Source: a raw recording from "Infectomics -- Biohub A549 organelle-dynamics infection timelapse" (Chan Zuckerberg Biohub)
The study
An archive of live A549 human lung adenocarcinoma cells carrying fluorescent reporters, imaged over time by light-sheet fluorescence and label-free microscopy, uninfected or infected with Zika or dengue virus. In this experiment 30 fields received Zika virus (MOI 5) and 6 fields, all in well D6, were uninfected controls.

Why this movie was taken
It is one of the uninfected fields, for comparison with the Zika wells; no virus or vehicle was added. It was not chosen for any event. Left, fluorescence: green, G3BP1 (cytosolic; gathers in stress granules); magenta, pAL17, a viral infection reporter. From general knowledge, not the record, such flavivirus sensors are anchored in the endoplasmic reticulum and move into the nucleus once cut by the viral protease. Right, phase of the same field, one plane. 55 frames, 30 min apart, from about 3 to 30 h after the other wells were infected; 0.227 µm per pixel. Fluorescence is a projection that may not span the whole cell depth, shown with gamma 0.7 and fixed contrast; bright parts can saturate. Bleaching, drift and focus are uncorrected. Fields of this well may overlap.

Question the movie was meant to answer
Without virus, how do the distributions of G3BP1 and the reporter, and the cells' shape, number and division, behave over this period?

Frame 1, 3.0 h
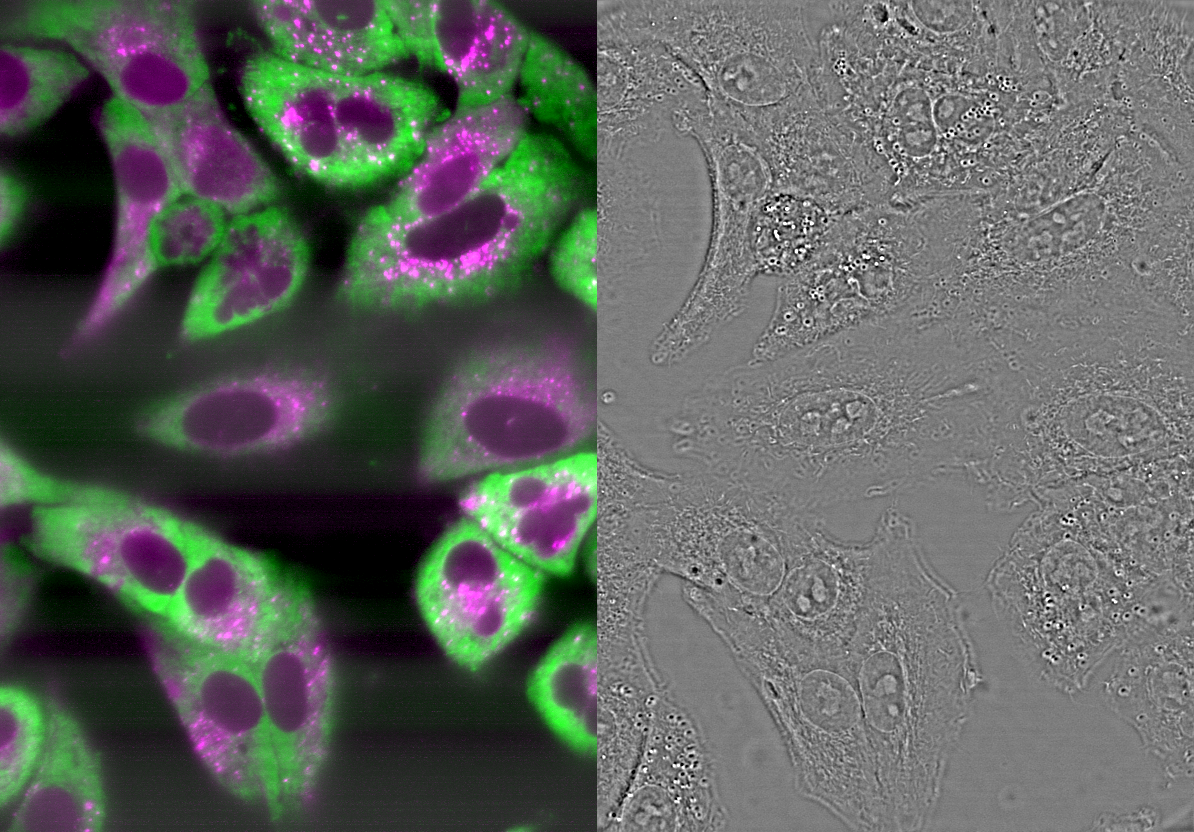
These are A549 cells, a lung adenocarcinoma line that spreads and divides on the substrate. Each carries two sensors. G3BP1 is an RNA-binding protein that normally stays dispersed in the cytosol; when translation initiation stalls and mRNA leaves polysomes, it condenses with that mRNA into stress granules. pAL17 should stay outside the nucleus, probably tethered to the ER, until a flavivirus protease cuts it and frees a fragment to enter. With no virus here, the field tests how both behave through ordinary growth, crowding and imaging.

At 3 h the cells look unstressed. G3BP1 fills the cytoplasm smoothly, is excluded from nuclei and forms no evident granules. Its level varies greatly between cells, probably through uneven expression, although thinly spread cells also project less signal. pAL17 gathers in bright perinuclear puncta, more clustered than a plain ER network, perhaps Golgi, lysosomes or aggregated reporter. Nuclei already hold a faint, even pAL17 signal, so without virus, nuclear signal does not by itself mean cleavage; leak or out-of-focus light could contribute.

Nuclei have prominent nucleoli, and no cell is clearly in mitosis. Several cells have lobed or multiple nuclei, suggesting past faulty divisions, and some hold many refractile vesicles, possibly lipid droplets or lamellar bodies. Open substrate leaves room to spread and divide.

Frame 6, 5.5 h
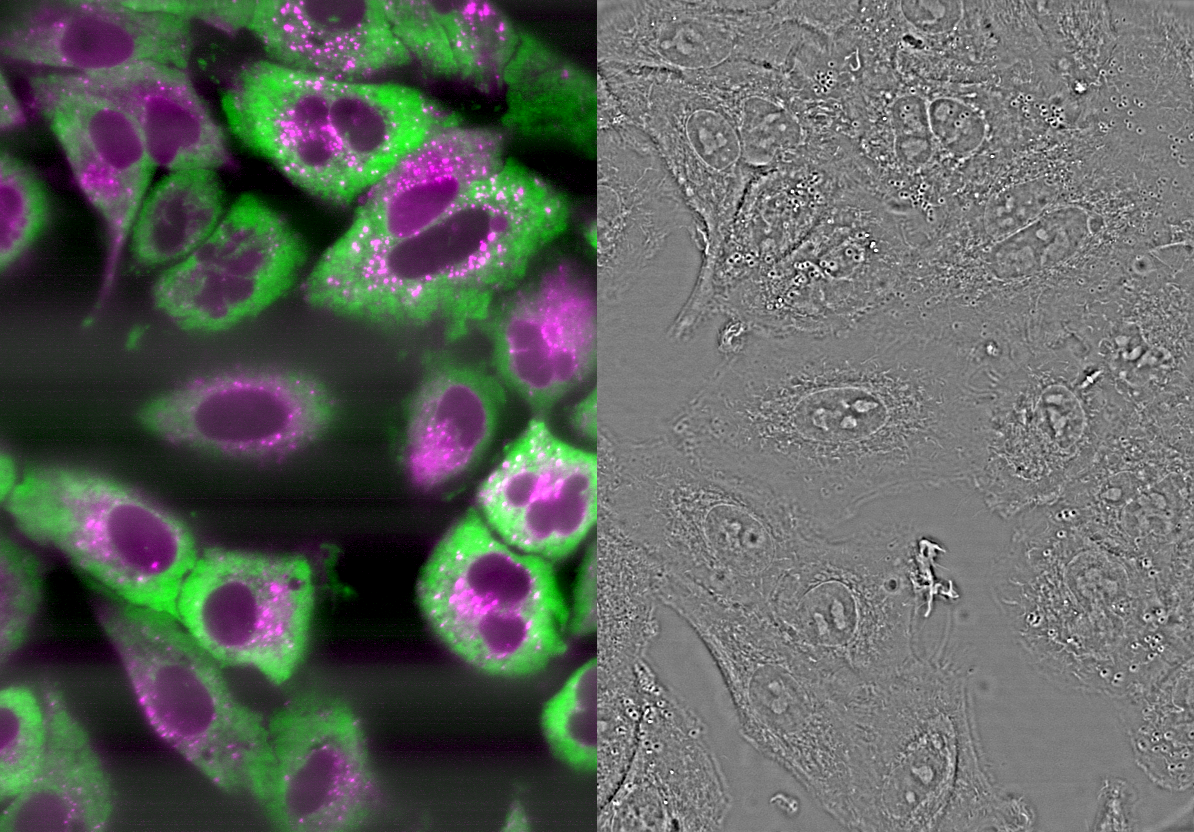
One well-spread cell completes mitosis, so the uninfected population is still cycling. Its nucleus is intact at 4.0 h. By 4.5 h the cell has drawn in, leaving retraction fibres that in other cells guide respreading. Its envelope has broken down, so G3BP1 and pAL17 signal mix around a central dark patch, probably condensed chromosomes excluding both proteins. By 5.0 h two daughters have rebuilt nuclei that exclude G3BP1. At 5.5 h a refractile bar between them may be the midbody.

pAL17 puncta scatter in mitosis and regroup beside the daughter nuclei, as Golgi or endolysosomes do once microtubules reorganise. One new nucleus is already lobed, but the mother's nucleus was itself cleft at 3.5 h, with pAL17 in the cleft. Lobing therefore existed on both sides of this division; uneven envelope reassembly or indentation by the organelle cluster could shape it.

Elsewhere the paired cells below crawl apart and the compact vesicle-filled cell spreads. G3BP1 forms no clear stress granules, even in the dividing cell, so this mitosis did not visibly trigger that response.

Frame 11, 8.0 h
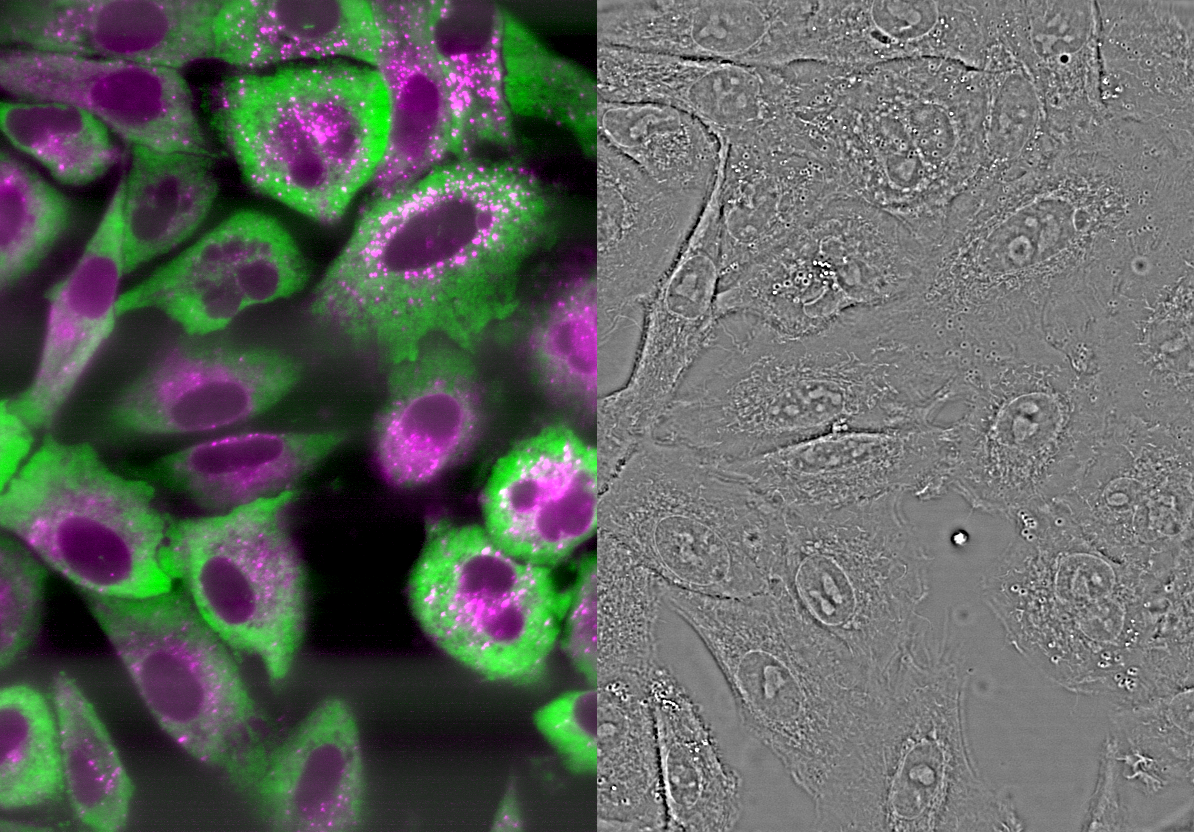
A second cell, the well-spread one in the central gap, divides quickly. At 7.0 h its nucleus still excludes G3BP1, but the nucleoli are no longer distinct in phase, suggesting prophase. By 7.5 h it is already pinching in two, with two dark patches, probably segregated chromosomes, toward its ruffling, fibre-anchored poles. Envelope breakdown through early cytokinesis therefore took under about 30 min. By 8.0 h both daughters have rebuilt nuclei and respread, with a refractile spot between them that is probably the midbody.

pAL17 puncta regroup mainly on the far side of each daughter nucleus, a likely centrosomal position. The new nuclei hold about as much diffuse pAL17 as the mother's did, so the mixing of pools in mitosis has not visibly trapped extra reporter there. Both nuclei are smooth, so division need not leave them lobed.

Nearby, the tailed cell widens its process and moves its nucleus into it, migrating into open space. A lower-left edge cell draws in sharply at 6.0 h and respreads narrower by 6.5 h; this may be a division with one daughter out of view, or a transient contraction. G3BP1 stays dispersed without clear stress granules.

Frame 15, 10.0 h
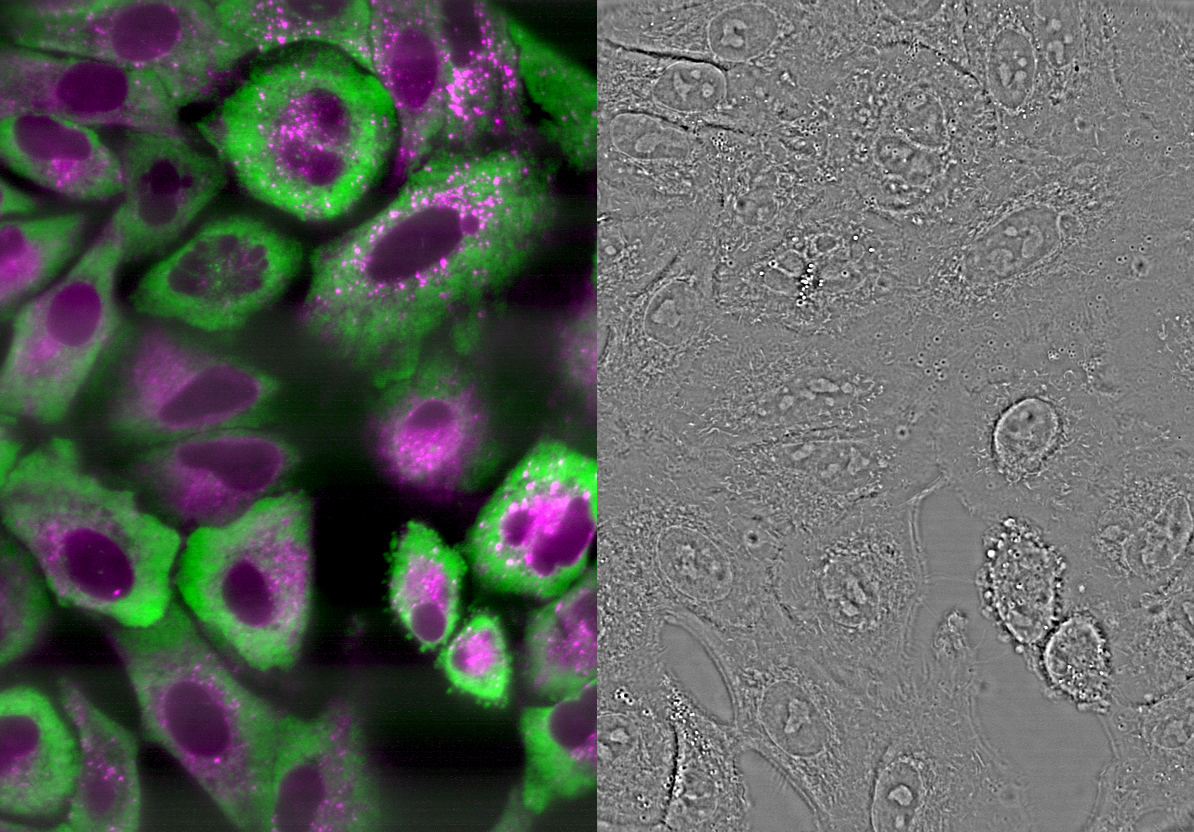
A cell with two nuclear profiles, evidently binucleate or deeply lobed, divides, so abnormal nuclear form does not block cycling here. Both profiles exclude G3BP1 at 8.5 h. By 9.0 h the cell has rounded and both envelopes have broken down: G3BP1 fills it and pAL17 puncta gather in coarse clumps. In other binucleate cells, nuclei sharing cytoplasm enter mitosis together and can pool chromosomes on one spindle, giving mononucleate polyploid daughters.

By 9.5 h two unequal daughters have separated, and by 10.0 h the larger shows one large nuclear profile, though its pAL17 cluster could hide others. Both still bleb and, unlike earlier daughters, have not spread flat; probably strong cortical contraction is slow to relax. Early apoptosis is possible, but the smaller daughter enlarges, arguing against it so far. G3BP1 fills the blebs as free cytosol, without clear stress granules.

A cell at the left edge also rounds on retraction fibres at 9.0 h and a nucleated cell has respread there by 9.5 h, probably another mitosis. The previous daughters widen side by side; their putative midbody shifts to the end of the cleft by 9.5 h and is gone by 10.0 h, consistent with abscission.

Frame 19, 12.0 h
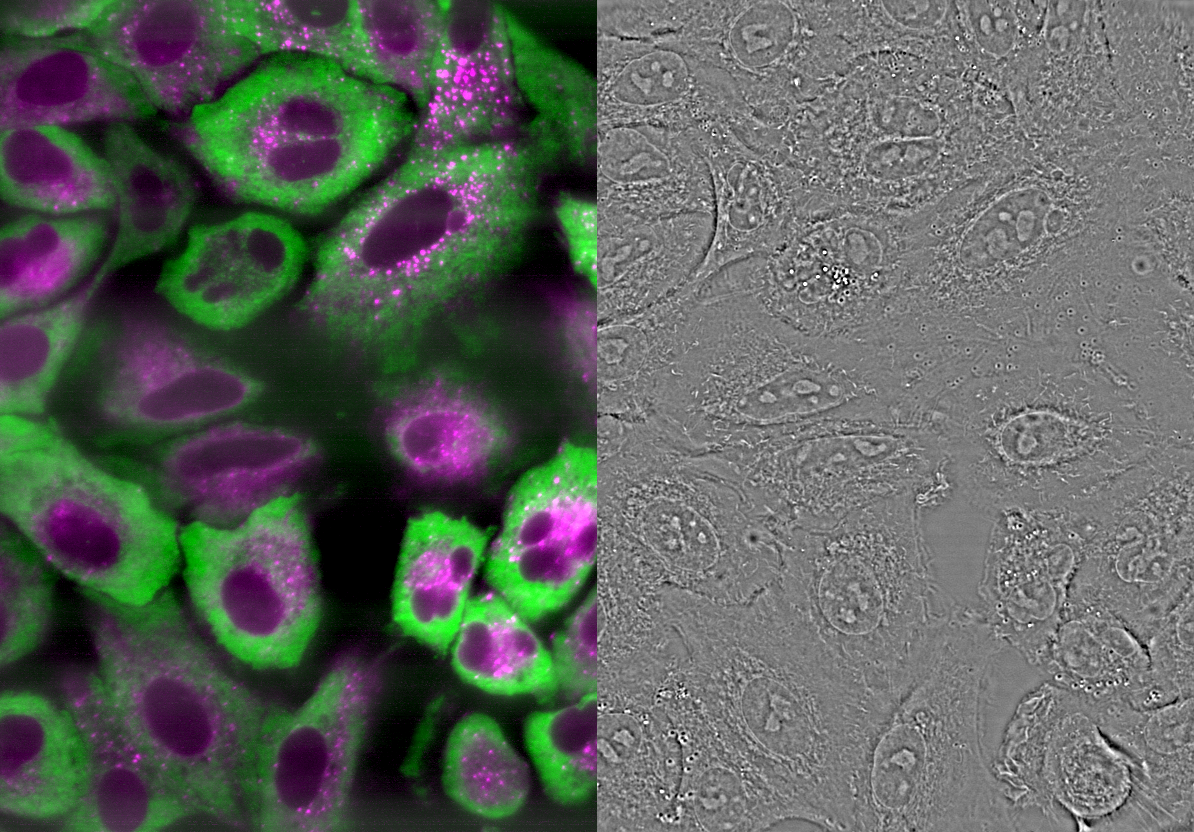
The daughters of the binucleate cell recover slowly from division. Their blebs fade over about two hours as both cells widen and flatten, so the cortex probably relaxes as adhesion returns, and early apoptosis now looks unlikely. Their nuclei, however, are abnormal. Each daughter shows several G3BP1-free profiles by 12.0 h, usually a large or lobed one plus a smaller one; in the larger daughter a small second profile appears beside the pAL17 cluster at 10.5 h. Chromosomes probably segregated unevenly, perhaps on a multipolar spindle, and envelopes closed around separate groups; in cultured bronchial epithelial cells, binucleate cells give aneuploid daughters through both multipolar and bipolar divisions (PMC5355243). Connected lobes or indentation by the pAL17-rich cluster between the profiles remain possible. Division here appears to perpetuate rather than correct nuclear abnormality.

Nearby, the lower spindle-shaped cell pushes a process into the open substrate, consistent with migration. By 12.0 h a ruffling cell occupies the space at the lower edge, probably having crawled in. G3BP1 still forms no clear stress granules.

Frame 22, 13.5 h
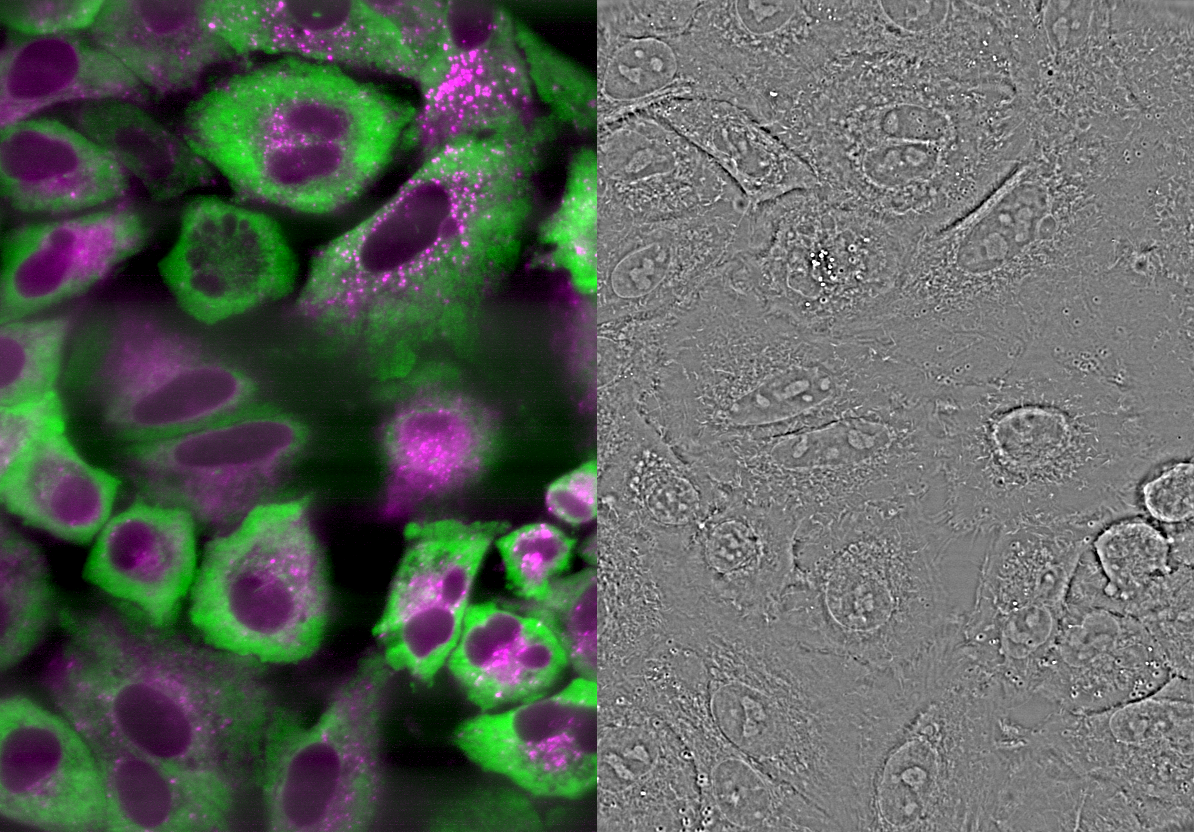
Two more cells divide, so division stays frequent without virus. The bright mononucleate cell at the left goes first: at 12.5 h its nuclear envelope is gone while the cell is still broad, at 13.0 h it is pinched in two, and by 13.5 h both daughters have nuclei and are flattening. Its G3BP1 dims in mitosis and is bright again within an hour, too fast to suggest wholesale loss and resynthesis; dilution into nuclear volume and rounding partly beyond the projected depth are likelier.

A second cell with several nuclear profiles, at the right, keeps them until 12.5 h, rounds with coarse pAL17 clumps by 13.0 h, and has split by 13.5 h. Its daughters have rebuilt nuclei but remain rounded; having split later, they do not yet show slow recovery.

The earlier binucleate cell's daughters keep separate large and small profiles, strengthening the case for lasting nuclear abnormality. G3BP1 forms no clear stress granules.

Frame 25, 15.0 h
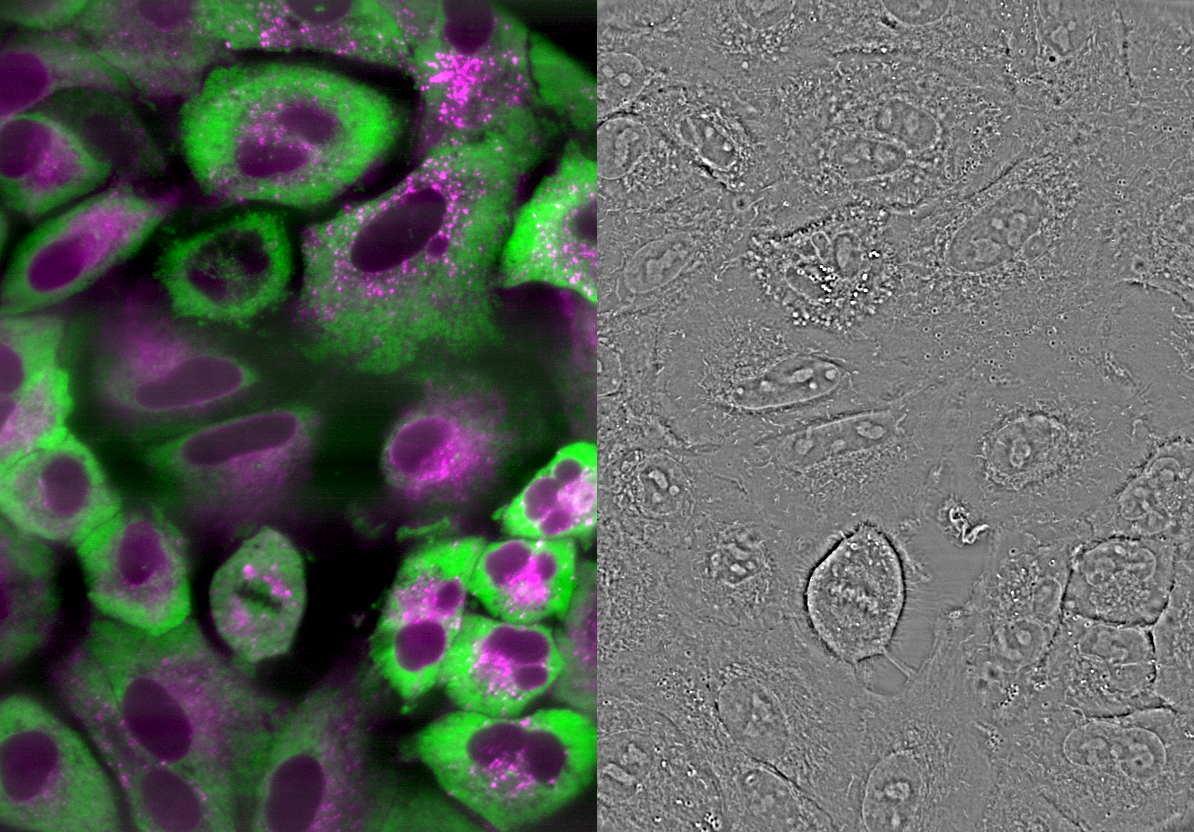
Another cell enters mitosis, and this time the metaphase plate is visible. At 14.5 h the cell, in the lower centre, is probably in prophase: it is smoothing its outline, its nucleus still excludes G3BP1, and its nucleoli have lost definition. By 15.0 h it has narrowed and its chromosomes form a plate that excludes G3BP1 and pAL17. The plate lies across the cell's long axis, so the spindle probably runs lengthwise. pAL17 puncta sit on both sides of it, perhaps partitioning with Golgi or endolysosomal membrane; G3BP1 stays even, without granules.

The right-hand daughters from 13.5 h flatten within about an hour or so, but each contains several nuclear profiles, so a second abnormal lineage fails to restore single smooth nuclei. Slow recovery is therefore not a fixed consequence of such divisions.

The vesicle-filled cell develops a beaded rim by 15.0 h as its refractile vesicles disperse. The rim beads contain G3BP1, so are probably small blebs; peripheral granules are less likely. Whether this is stress or transient contraction is unclear.

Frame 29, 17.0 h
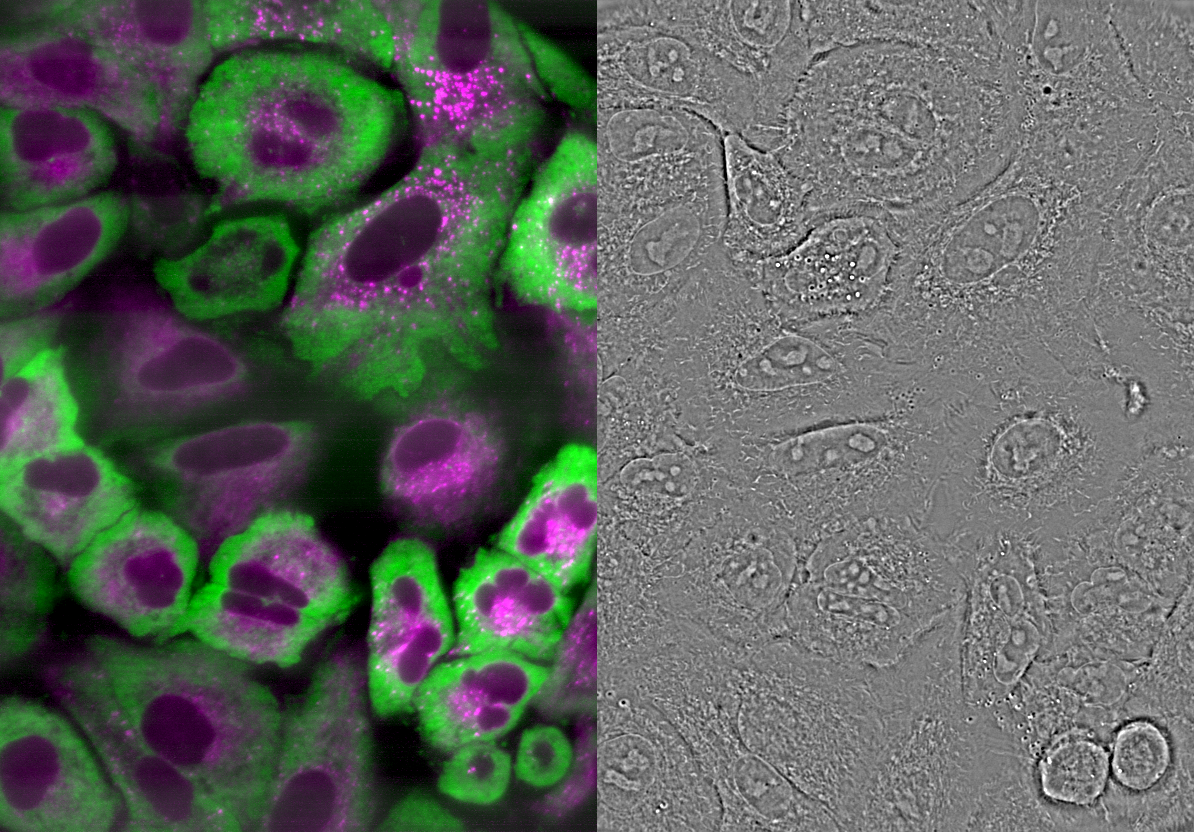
Two cells pass through mitosis, and the vesicle-filled cell recovers. The lower-centre cell goes from metaphase at 15.0 h to two daughters with rebuilt nuclei by 15.5 h, each with pAL17 gathered on the side facing away from its sister. A cleft separates them at first, but by 17.0 h their nuclei lie flat against each other within a nearly continuous outline. They may be tightly apposed sisters; furrow regression, a known route to binucleate cells, is also possible.

A cell at the lower right, with a bilobed or double nucleus at 15.0 h, keeps its envelope until 16.0 h. By 16.5 h it has rounded around an apparently single plate, so its chromosomes probably pooled on one spindle. At 17.0 h it is two round, similarly sized daughters, too early to judge their nuclei.

The vesicle-filled cell loses its beaded rim by 15.5 h, favouring transient blebbing over peripheral granules. The large cell above the central gap pushes out a scalloped lamella. No clear stress granules form.

